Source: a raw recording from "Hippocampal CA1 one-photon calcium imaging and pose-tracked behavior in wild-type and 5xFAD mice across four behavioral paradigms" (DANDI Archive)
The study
The collection was made for asking how hippocampal CA1 cells represent place, movement, objects and context across days, genotypes and treatments. Mice explored open fields or did a contextual fear task. This is one recording of many, not chosen for what it shows.

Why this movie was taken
Wild-type male mouse H09, 7 months old, no drug stated, freely explores a round 98 cm arena with a plain control floor, first of two sessions. A head-mounted miniscope images dorsal CA1 through a GRIN lens; virally expressed GCaMP6s brightens as calcium rises. Left: fluorescence, fixed contrast. Right: local dF/F above each pixel's 30th percentile, diffuse background removed, black 0 to white +12.7%; field-wide changes show only on the left. Pixels 2.53 µm. The clip is 59.43 s, 178 frames, starting 146 s into the session; 10 raw frames are averaged per frame (about 0.34 s), so fast changes blur. Rigid motion correction; bleaching uncorrected; lossy compression leaves blocky texture. The animal is not shown. Scored rearing: 0.5-1.5, 13.3-14.2, 22.0-23.1, 34.2-35.2, 49.3-49.9, 52.7-54.6 s. Centre zone: 3.4-11.6, 16.0-18.6, 29.6-33.7, 39.0-39.5, 40.4-49.1, 58.5-59.4 s; otherwise by the wall. Mean speed per 2 s: 3-23 cm/s.

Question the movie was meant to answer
Which spots in the field change brightness, when, and does this relate to the mouse's position, speed or rearing?

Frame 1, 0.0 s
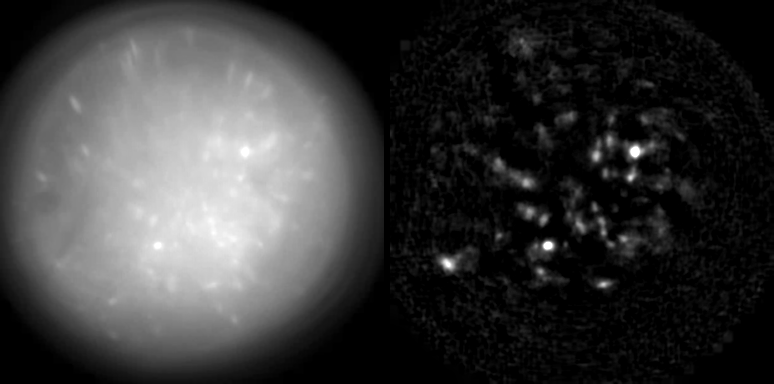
Pyramidal neurons of dorsal CA1, packed in a thin layer beneath the GRIN lens, are probably most of the cells seen here. They integrate input from CA3 and entorhinal cortex while local interneurons keep firing sparse. Spikes, especially bursts, open voltage-gated calcium channels, and GCaMP6s brightens as it binds the calcium that enters. The sensor takes around a second or more to dim, so each spot reports recent firing rather than single spikes. In other work, many CA1 cells fire in place fields, and some are tuned to speed or behaviour. This recording asks whether the active set shifts as the mouse moves between wall and centre, changes speed or rears.

At the start, a small subset of cells carries raised calcium. Two compact somata are strongest, with another near the edge of the field and dozens of weaker spots, mostly central. Several elongated profiles toward the periphery glow in raw fluorescence but barely register in dF/F, so they contain sensor without a clear calcium rise. The broad haze is probably out-of-focus cells and neuropil. The mouse is by the wall, just before a scored rear, but one frame cannot show whether these signals are rising or decaying, and unbleached early frames may slightly inflate dF/F.

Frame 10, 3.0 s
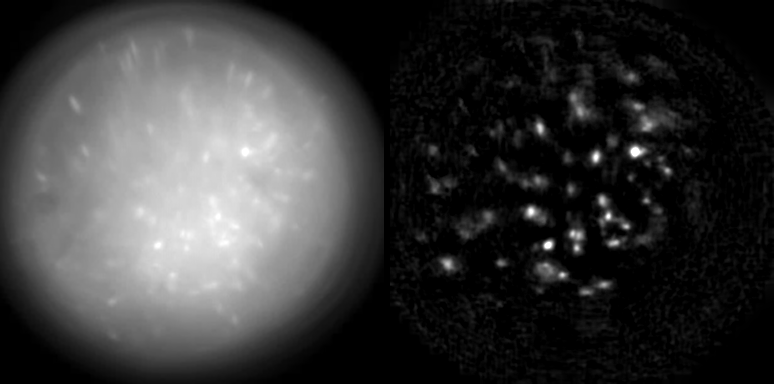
More CA1 cells become active during and just after the first rear, and the set partly turns over within three seconds. As the rear begins (0.5-1.5 s), an upper-central soma switches on by 0.7 s and another near the middle by about 1.0 s; the middle one fades quickly, as calcium is probably cleared faster than sparse spikes replace it, while the upper one declines slowly. A tight group of small somata in the lower-central field joins from 1.3-1.7 s, straddling the end of the rear, and a neighbouring pair follows by about 2.7 s. By about 2 s roughly twice as many cells are bright as at the start.

The two strongest somata saturate dF/F, but in raw fluorescence both dip during the rear and recover by 2-3 s, so they probably fire again or come back into focus. The edge cell weakens. Raw haze brightens by about 5% until 1.3 s and falls as the rear ends, perhaps from neuropil input or a change in light collection as the head tilts.

The mouse is still by the wall, so centre entry cannot explain the later group. One rear cannot separate rearing tuning from position, speed or chance.

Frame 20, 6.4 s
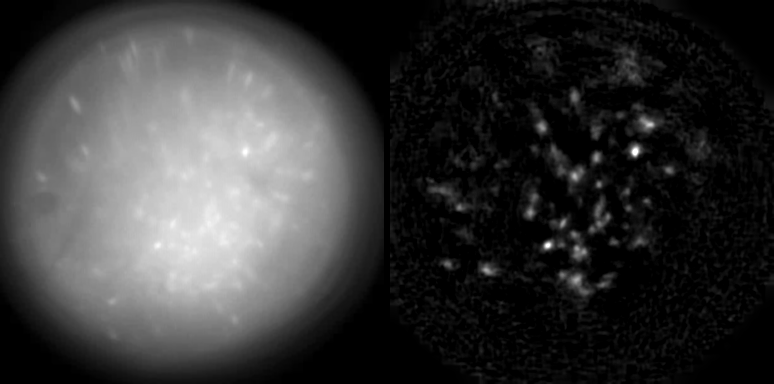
The active CA1 set keeps turning over as the mouse leaves the wall for the centre at 3.4 s, through staggered replacement rather than a synchronized switch. The post-rear cluster of small lower-central somata loses its sharp peaks by about 4.7 s. A mid-field soma beside it also fades, as does the edge cell. A new lower-left cell emerges at 4.0 s, is strong by 4.7 s and holds until about 6 s. The upper-central soma that lit during the rear brightens again at 4.0-4.4 s, now with a faint tail, perhaps a dendrite or a blurred neighbour, which suggests renewed firing. An upper-right soma, only moderate until then, jumps at 4.4 s and peaks near 5 s. An elongated central profile follows by about 5 s, and a diffuse lower-central source by 6.4 s.

This sequence would fit place cells firing as the mouse crosses successive locations, but one crossing cannot show that. The strongest upper soma remains bright across wall and centre, arguing against simple zone tuning. The softer, stretched profiles and clearer dark patch at the left could reflect a slight focus or tissue shift, so the diffuse newcomers are less secure than the compact cells.

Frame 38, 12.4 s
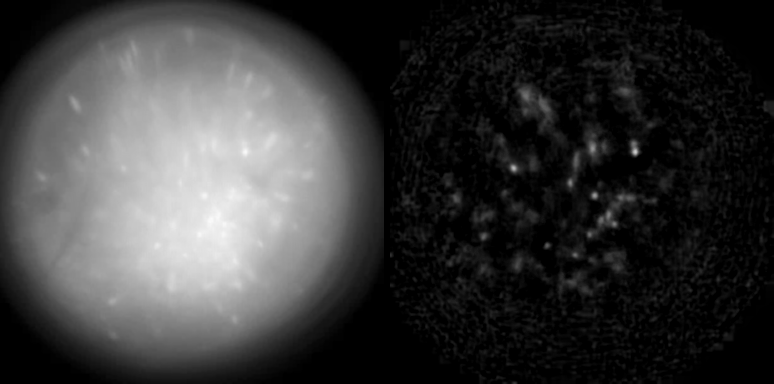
CA1 activity thins while the mouse runs through the centre at its fastest (about 15-23 cm/s in 2 s averages), even as the remaining activity passes from cell to cell. Only about a quarter as many cells are bright near 11 s as at 5 s, so fewer neurons are firing strongly, or fast-changing input drives each too briefly for the slow sensor. An upper-central soma peaks near 7.4 s, then loses its compact peak. A lower-central soma rises as it fades, is strongest around 8.4 s and gives way by 10.4 s to a small group beside it. A mid-field soma flares by 11.4 s and has largely faded a second later, consistent with a brief burst followed by calcium clearance.

The long-active lower soma declines over several seconds, which suggests dwindling firing rather than decay from one burst. The strongest upper soma outlasts it but is weaker by 12.4 s.

The mouse returns to the wall at 11.6 s, after the mid-field flare began; a soma to its left is clear only by 12.4 s. Zone alone cannot explain these steps. The sequence still fits place coding, though speed could contribute. The broad upper patch growing from about 10.4 s is probably out-of-focus cells or dendrites, with a focus shift possible.

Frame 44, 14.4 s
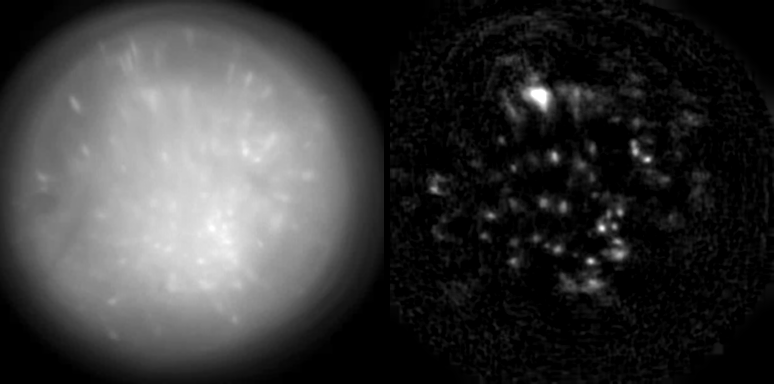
CA1 shifts from handing activity between a few cells to a broader co-activation during the second rear (13.3-14.2 s, by the wall). From 13.8 s, many compact somata scattered through the middle and lower field gain signal within about half a second, and a neighbour joins the long-active upper soma. Shared excitatory drive or briefly relaxed inhibition could produce this; in rats, rearing goes with stronger high-frequency theta in dorsal hippocampus [PMC10105745].

The rear cannot have started all of it. Part of the lower-central group is already brighter at 13.1 s, and the broad upper patch was present beforehand. That patch condenses from 13.4 s into the strongest source, saturating the display by about 14.1 s, consistent with sustained firing by one or several blurred cells. The earlier elongated profile and upper-central soma fade meanwhile.

Raw haze is brightest at 13.8-14.1 s, within the rear, and drops about 4% by 14.4 s, just after it ends, much as at the first rear. Neuropil calcium may rise and fall with the posture, but changed light collection or focus could do the same, so the apparent recruitment may be exaggerated.

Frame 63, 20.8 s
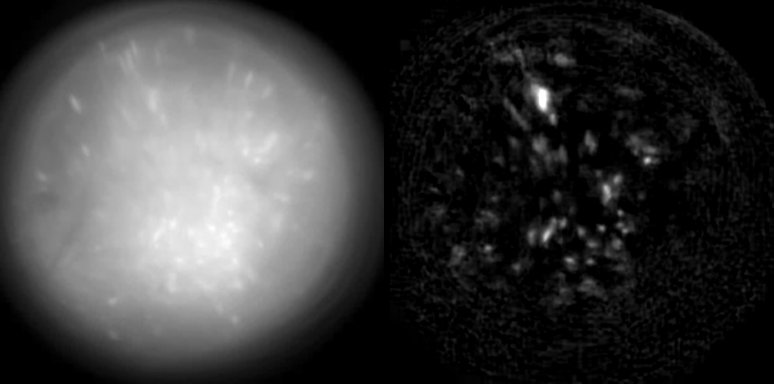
The broad co-activation begun at the second rear outlasts it: bright compact spots are most numerous at about 15 s, a second after the rear ends, and many cells stay active for several more seconds while the membership changes. The row of mid-field somata fades by 16.5 s, about as fast as GCaMP6s dims after a brief burst, while a compact lower-right soma stays bright, probably through renewed firing. The mouse is moving slowly (3-4 cm/s) until about 18 s.

New cells join in sequence. A central soma and a lower-left one appear by 16.5 s, just after the mouse enters the centre (16.0 s). An adjacent lower-middle pair peaks near 18.8 s, around the return to the wall (18.6 s), and an upper-right soma strengthens. The lower-left cell weakens by 19.8 s. This would fit place fields along the path, but one crossing cannot show it.

The strongest upper source shrinks from a broad patch to a narrower core, yet stays active from wall to centre and back.

Raw haze keeps falling to about 17.5 s, then climbs by roughly a tenth by 20.8 s, when several profiles look stretched or streaked. Neuropil calcium may be rising, but a focus shift is possible, so the newest elongated sources are uncertain.

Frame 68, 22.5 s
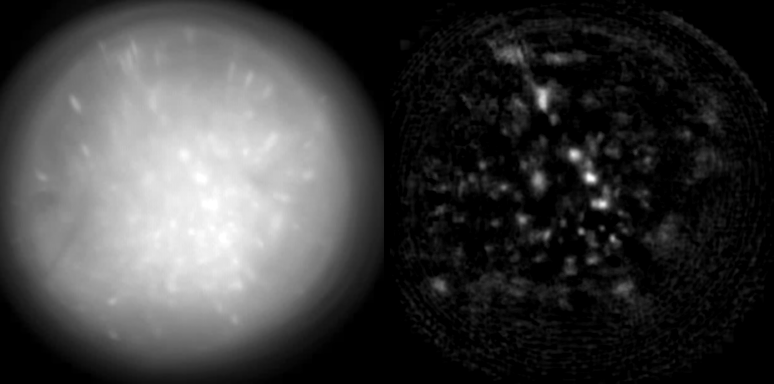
CA1 hands activity to a short row of three mid-field somata as the third rear begins, but the change starts before it. The lowest cell sharpens beside a fading elongated source by 21.8 s, its neighbour is strong by 22.2 s, just after rear onset (22.0 s), and the third is strong by 22.5 s. All three also show in raw fluorescence. This staggered order suggests separate bursts rather than one shared trigger, and the mouse stays by the wall, so zone entry cannot explain it. So far the response is narrower than the recruitment at the second rear.

The long-active upper source dims gradually, probably as its firing wanes, while a diffuse patch grows at the outer end of a thin process reaching toward it, perhaps a dendrite. The upper-right soma and the lower-middle streaks fade too.

Raw haze brightens by about 4% from 21.8 s, as it did at the two earlier rears, soft peripheral patches appear and streaked profiles give way to rounder ones. Neuropil input may contribute, but a focus or light-collection change with the posture is also possible and could exaggerate the new cells' sharpness.

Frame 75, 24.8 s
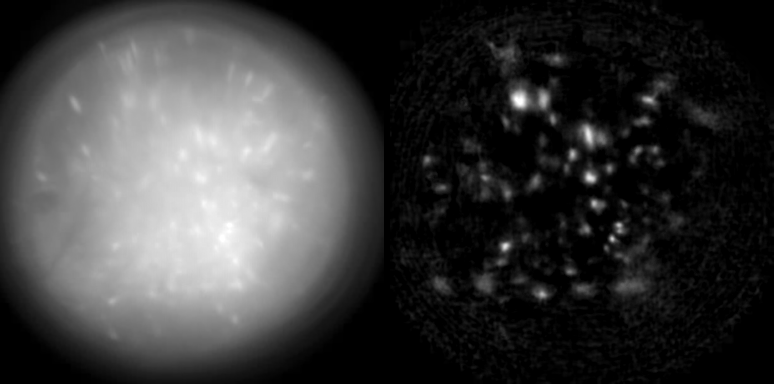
CA1 passes activity from the mid-field row to new cells around and after the end of the third rear (23.1 s), and the active set broadens again by 24.8 s as the newcomers outnumber the cells that fade. The row peaks at about 22.8 s. The two outer cells then fade over about two seconds, as expected if calcium clears after a burst, while the middle one holds, suggesting renewed firing. A soma to their left peaks around 23 s and fades too.

A small lower-right soma is already rising at 22.5 s, within the rear, and is strong by 23.2 s. A soma beside the long-active upper source is clear by 24.2 s and an elongated upper-central source from 24.5 s, with a small lower-left soma. The soma beside the upper source keeps brightening until 24.8 s and now outshines it, so it is probably still firing. These last cells appear a second or more after the rear, with the mouse still by the wall, so neither event nor zone explains them; location or slow movement might.

Raw haze falls by about 6% between 22.8 and 24 s, as it did when the earlier rears ended, and soft patches shrink, consistent with less neuropil calcium or a returning focus.

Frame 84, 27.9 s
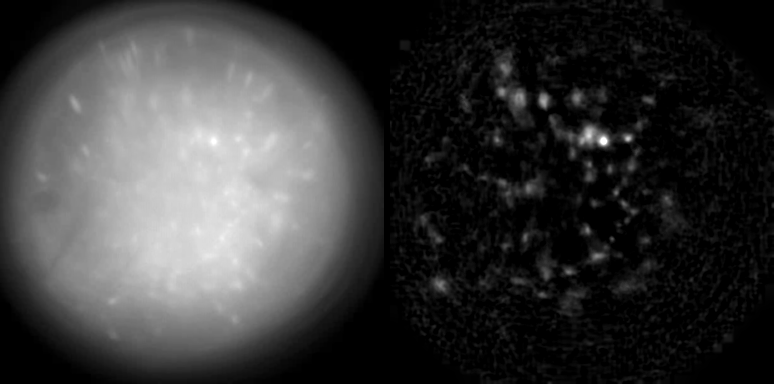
CA1 activity broadens to a peak near 25.5 s, then narrows toward one dominant cell as most of its neighbours go quiet. A compact soma beside the elongated upper-central source, at most faint at 24.8 s, is strong by 25.5 s and very bright by 26.2 s, and it stays bright through 27.9 s. It also stands out in raw fluorescence, so this is a secure calcium rise. A fast onset followed by a plateau of two seconds suggests repeated bursts, although display saturation hides the true peak.

The left cell of the upper pair fades from 25.5 s, while its long-active neighbour regains a sharper profile by 27.5 s. The mid-field row, the lower-left pair and the small lower-right group also decline, as expected when firing stops and calcium clears; by 27.9 s about half as many cells are bright as at the peak. A small soma beyond the dominant cell joins by 27.5 s.

The mouse stays by the wall without rearing, so neither zone entry nor rearing explains the handover; location along the wall or rising speed could. Static profiles outside the active area do not blur over these seconds, so a focus shift is unlikely to be the main cause of the quieting.

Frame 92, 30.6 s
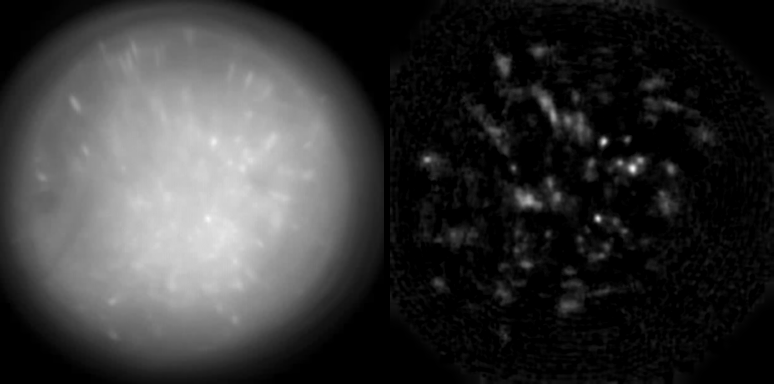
CA1 hands activity from the single dominant cell to several new ones as the mouse leaves the wall for the centre (29.6 s). The dominant soma stays very bright until about 28.9 s, then dims slowly and is still visible at 30.6 s, as expected if its bursts wane while calcium clears. Its elongated neighbour drops out by 30.2 s.

The replacements are staggered. A small mid-left soma appears by 29.2 s and is fading a second later. A tight pair just below the dominant cell emerges at 29.5 s and is strong by 30.2 s, and a compact lower-central soma rises until 30.6 s, clear in raw fluorescence too. A mid-field cluster also strengthens. The pair starts almost at the zone crossing, so place coding would fit, but speed or chance could too.

The long-active upper source stretches into a streak while other streaks appear nearby, so focus has probably shifted again; the compact newcomers are more secure than these elongated ones.

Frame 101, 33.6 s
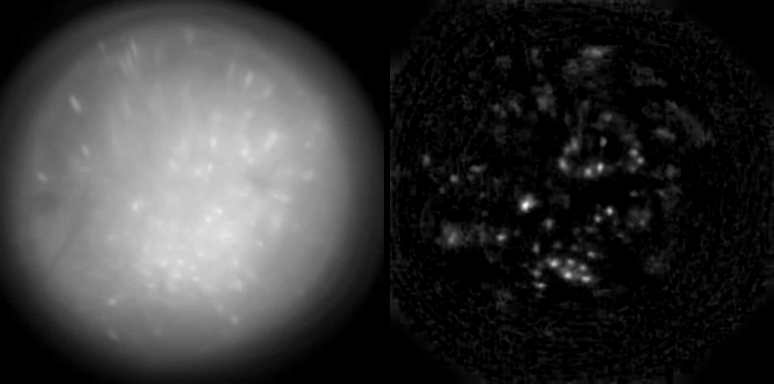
CA1 recruits local groups of cells in turn while the mouse stays in the centre without rearing, moving slowly. A band of upper-central somata appears by 31.6 s, resolves into two strong cells by 32.6 s and is fading by 33.6 s. The blurred mid-field cluster condenses into one compact soma that peaks around 32.6-32.9 s, and about a dozen small, mostly dim lower-central somata join from 32.2 s, narrowing to a tight group by 33.6 s.

Meanwhile the formerly dominant soma and the pair below it fade, and the lower-central soma dims while its neighbour rises, as expected when firing ends in some cells and begins in others. Losses balance gains, so the number of strongly active cells across the field barely changes; this is a regrouping and remains well below the co-activation that followed the second rear. Shared input as the mouse crosses nearby locations could drive each group, though chance could too.

Upper streaks vanish as lower somata sharpen in raw fluorescence, so a focus shift may exaggerate the lower group, although static profiles elsewhere do not sharpen. It cannot easily explain the different timing of the upper band and lower group.

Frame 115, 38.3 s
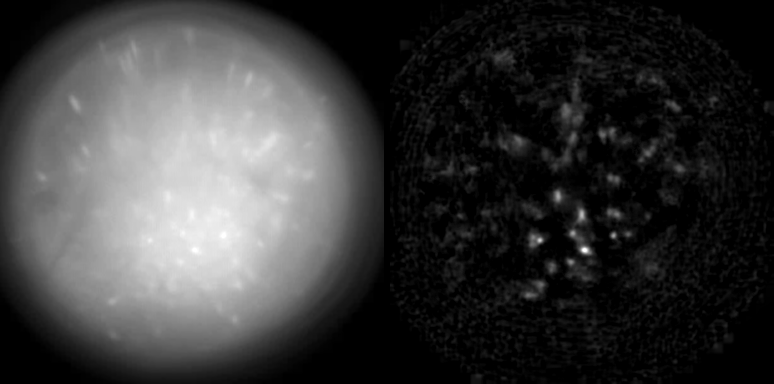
CA1 replaces its mid-field and lower-central activity with a new set of cells after the mouse returns to the wall (33.7 s) and rears (34.2-35.2 s), while the whole field briefly brightens. Raw haze rises by about 9% from 33.6 to 34.6 s and loses most of that by 35.3 s. The rise starts just before the scored rear and scales with local brightness across the field, so it could be synchronous neuropil calcium or a change in light collection as the head lifts.

Few somata are recruited. The compact mid-field soma and the small lower-central group are fading or blurring by 35.3 s, while an upper-right soma flares and is much weaker by 35.9 s, consistent with a short burst. A source at the lower edge is present by 35.3 s, and a lower-left soma peaks around 35.9 s and then declines. A lower-central soma rises from 36.6 s to dominate by 37.6 s, and a small central soma strengthens until 38.3 s. The lower-left and lower-central cells also stand out in raw fluorescence. The fourth rear thus lacks the soma recruitment of the second. Place coding along the wall or changing speed still fits.

Lower somata sharp in raw fluorescence at 33.6 s later blur, so focus may have shifted, making the upper patches and streak less secure.

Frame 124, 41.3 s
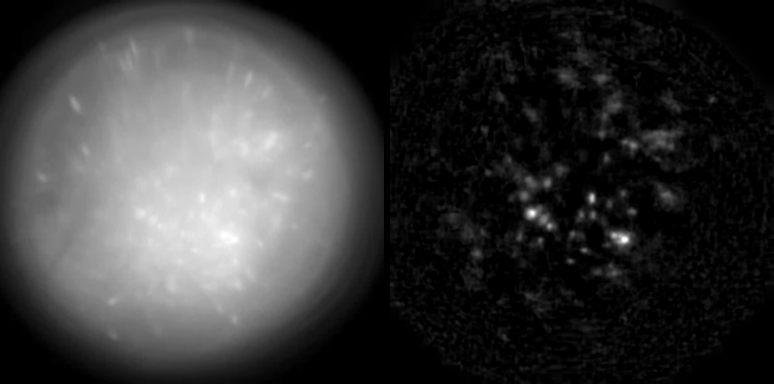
CA1 passes activity from the lower-central soma to two separate groups, in steps, as the mouse moves between wall and centre. The lower-central soma dims steadily from 38.3 s and is faint by 41.0 s, as expected when firing stops and calcium clears. The small central soma above it fades too.

A compact lower-left soma appears by 39.3 s, around the brief centre entry (39.0-39.5 s), and is strong by 39.6 s. It then fades while its neighbour becomes strong by 40.3 s and dominates by 41.0 s. A lower-right pair is faint at 40.3 s but very bright by 41.0 s, also in raw fluorescence, and another central soma rises alongside it. These last two straddle the centre entry at 40.4 s, with no rear, so place coding fits, as could speed.

The neighbour's early rise, with the mouse back by the wall, argues against a single zone-triggered switch. The diffuse upper-right patch and shifting upper streaks may reflect focus.

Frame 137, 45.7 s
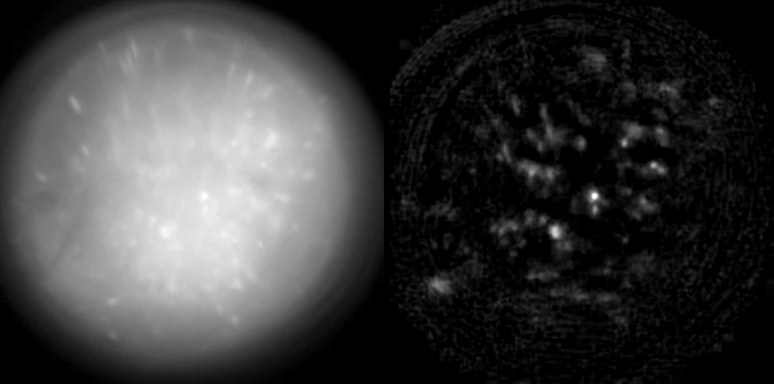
CA1 passes activity along a row of neighbouring somata while the mouse stays in the centre without rearing, so neither a zone crossing nor a rear explains the steps. The lower-left soma that led at 41.3 s is joined by two neighbours by 42.0 s. The first two then fade, while the third is the brightest by 43.6 s and still strong at 45.7 s, clear in raw fluorescence too. That plateau suggests continued firing. The lower-right pair fades over about two seconds, as expected if bursts end and calcium clears.

A central soma active since about 41 s dims by 44.3 s, then flares by 45.7 s, probably from renewed bursting, though a close neighbour could contribute. A smaller right-hand soma rises by 44.3 s and persists. Successive place fields along the path would fit, as could speed.

The upper-left elongated source and upper-central band are less secure: upper streaks and rings at the field edge by 45.0-45.7 s point to tissue or focus movement.

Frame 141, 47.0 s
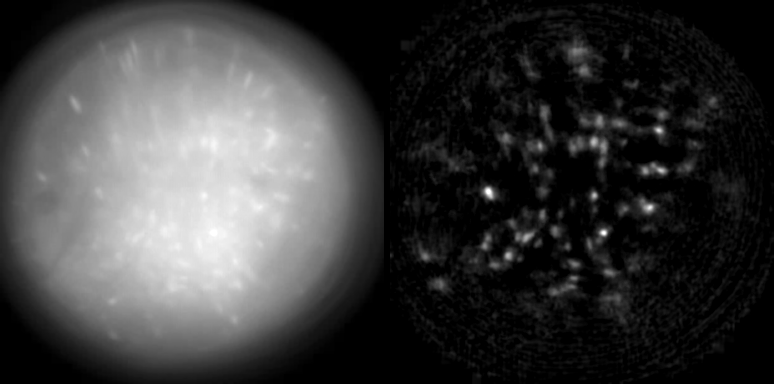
CA1 broadens from a few dominant cells to many co-active ones while the mouse stays in the centre without rearing and slows from about 17 to 6 cm/s, so broad recruitment needs neither a rear nor a zone crossing. The central soma and the third cell of the lower-left row fade within about a second, consistent with their bursts ending and calcium clearing. About three times as many cells are bright at 47.0 s as at 45.7 s.

The newcomers start in steps: a right-hand soma strengthens from 46.0 s and persists, a mid-left soma emerges at 46.3 s and is very bright by 46.7 s, and a small lower-central soma is faint at 46.7 s but strong by 47.0 s. Around them, clusters of small lower-left somata and an upper-central row gain signal. Shared excitatory input or relaxed inhibition could recruit the clusters, while the staggered bright cells fit place coding or changing speed.

Blurred patches resolve into small spots and the edge rings weaken, so refocusing may contribute to the clusters. Static profiles outside the active area do not sharpen at the same time, however, so much of the broadening is probably real calcium.

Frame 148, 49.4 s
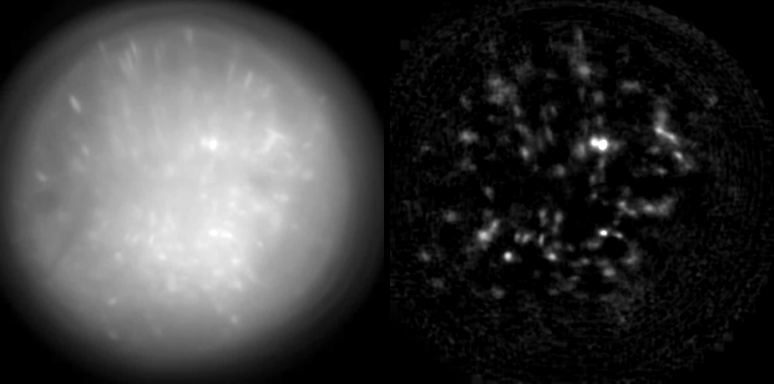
CA1 condenses its broad co-activation into one dominant pair of neighbouring somata while the mouse is still in the centre. The upper-central pair, only moderately bright at 47.0 s, strengthens together by 47.3 s. The right cell then pulls ahead by 47.7 s, and both stay bright through 49.4 s, clear in raw fluorescence too. That plateau suggests sustained bursting, though saturation hides the peak and light from the right cell may inflate its partner.

The mid-left soma fades over about a second, as expected after a brief burst. The small lower-central soma persists, so it is probably still firing. A lower-left soma dims by 48.3 s but is bright again at 49.0 s, suggesting renewed firing.

These onsets precede the return to the wall (49.1 s) and the fifth rear (49.3 s), so neither event triggered them; place or speed could. The lengthening upper-right streak may be a dendrite or blurred cells under shifting focus.

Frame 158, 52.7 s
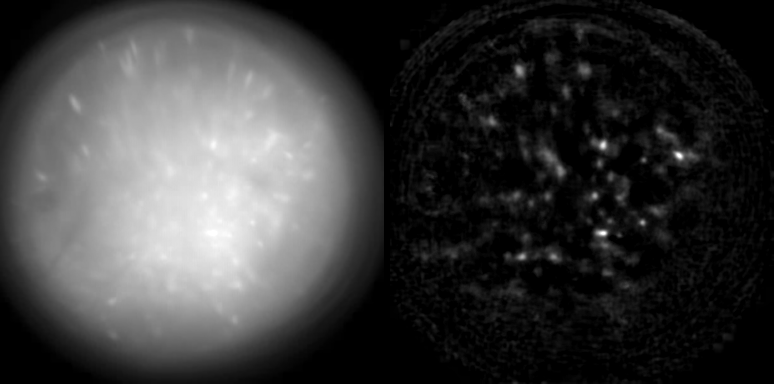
CA1 disperses activity from the dominant pair into several scattered cells while the mouse stays by the wall. The pair holds through the fifth rear (49.3-49.9 s), then dims gradually from about 50.4 s. Its right cell outlasts its partner, consistent with bursts waning at different times. An elongated lower-left source brightens until 50.0-50.4 s and is largely gone by 51.7 s.

The replacements are staggered: an upper-left soma by 50.4 s, another above it by 51.0 s, and small central and lower-right somata by 51.0 s. The small lower-central soma persists, so it is probably still firing. Most newcomers start after the rear without broad recruitment, again weakening a simple rearing explanation; location along the wall or speed still fits.

The upper-right streak gains a compact bright end from 50.4 s that outlasts the rest, suggesting an active soma there, perhaps with an attached process. A diffuse central source peaking near 51.7-52.0 s is less secure: raw haze brightens by 52.7 s and edge rings return, suggesting neuropil input or shifting focus as the sixth rear begins.

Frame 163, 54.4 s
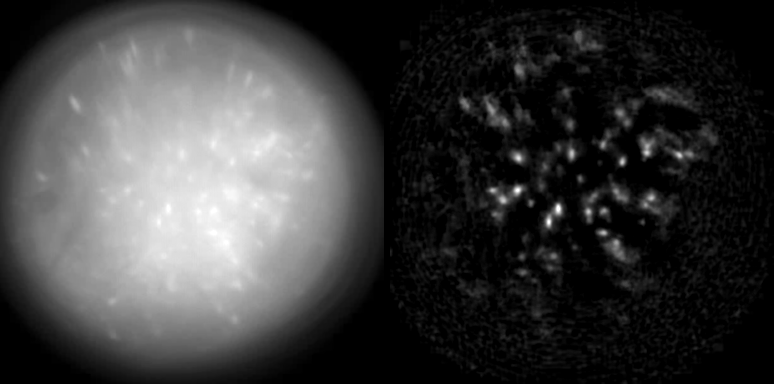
CA1 broadens again from a few active cells to many during the sixth rear (52.7-54.6 s, by the wall), but recruitment is stepped. A mid-field soma is faint at 53.1 s, very bright by 53.4 s and still strong at 54.4 s, suggesting continued firing. The neighbour just below it rises from 53.7 s and nearly matches it by 54.4 s. Two mid-left somata and a small central-right soma stand out by 54.1 s, with another mid-left cell following. Meanwhile the small lower-central soma and the compact end of the upper-right streak dim, probably as firing wanes.

Soma recruitment resembles that at the second rear more than the narrower responses to others, while similar broadening occurred without rearing. Rearing may therefore contribute, perhaps through shared excitatory input, but is neither necessary nor reliable for it; location or speed could matter too. Raw haze, by contrast, brightens again with this rear, by about 5% up to 53.4 s, as at most earlier rears.

Many raw profiles gain contrast, even static ones, as the diffuse central source disappears, so a change in light collection or focus probably exaggerates the recruitment. The staggered mid-field pair is more secure than the stretched upper patches.

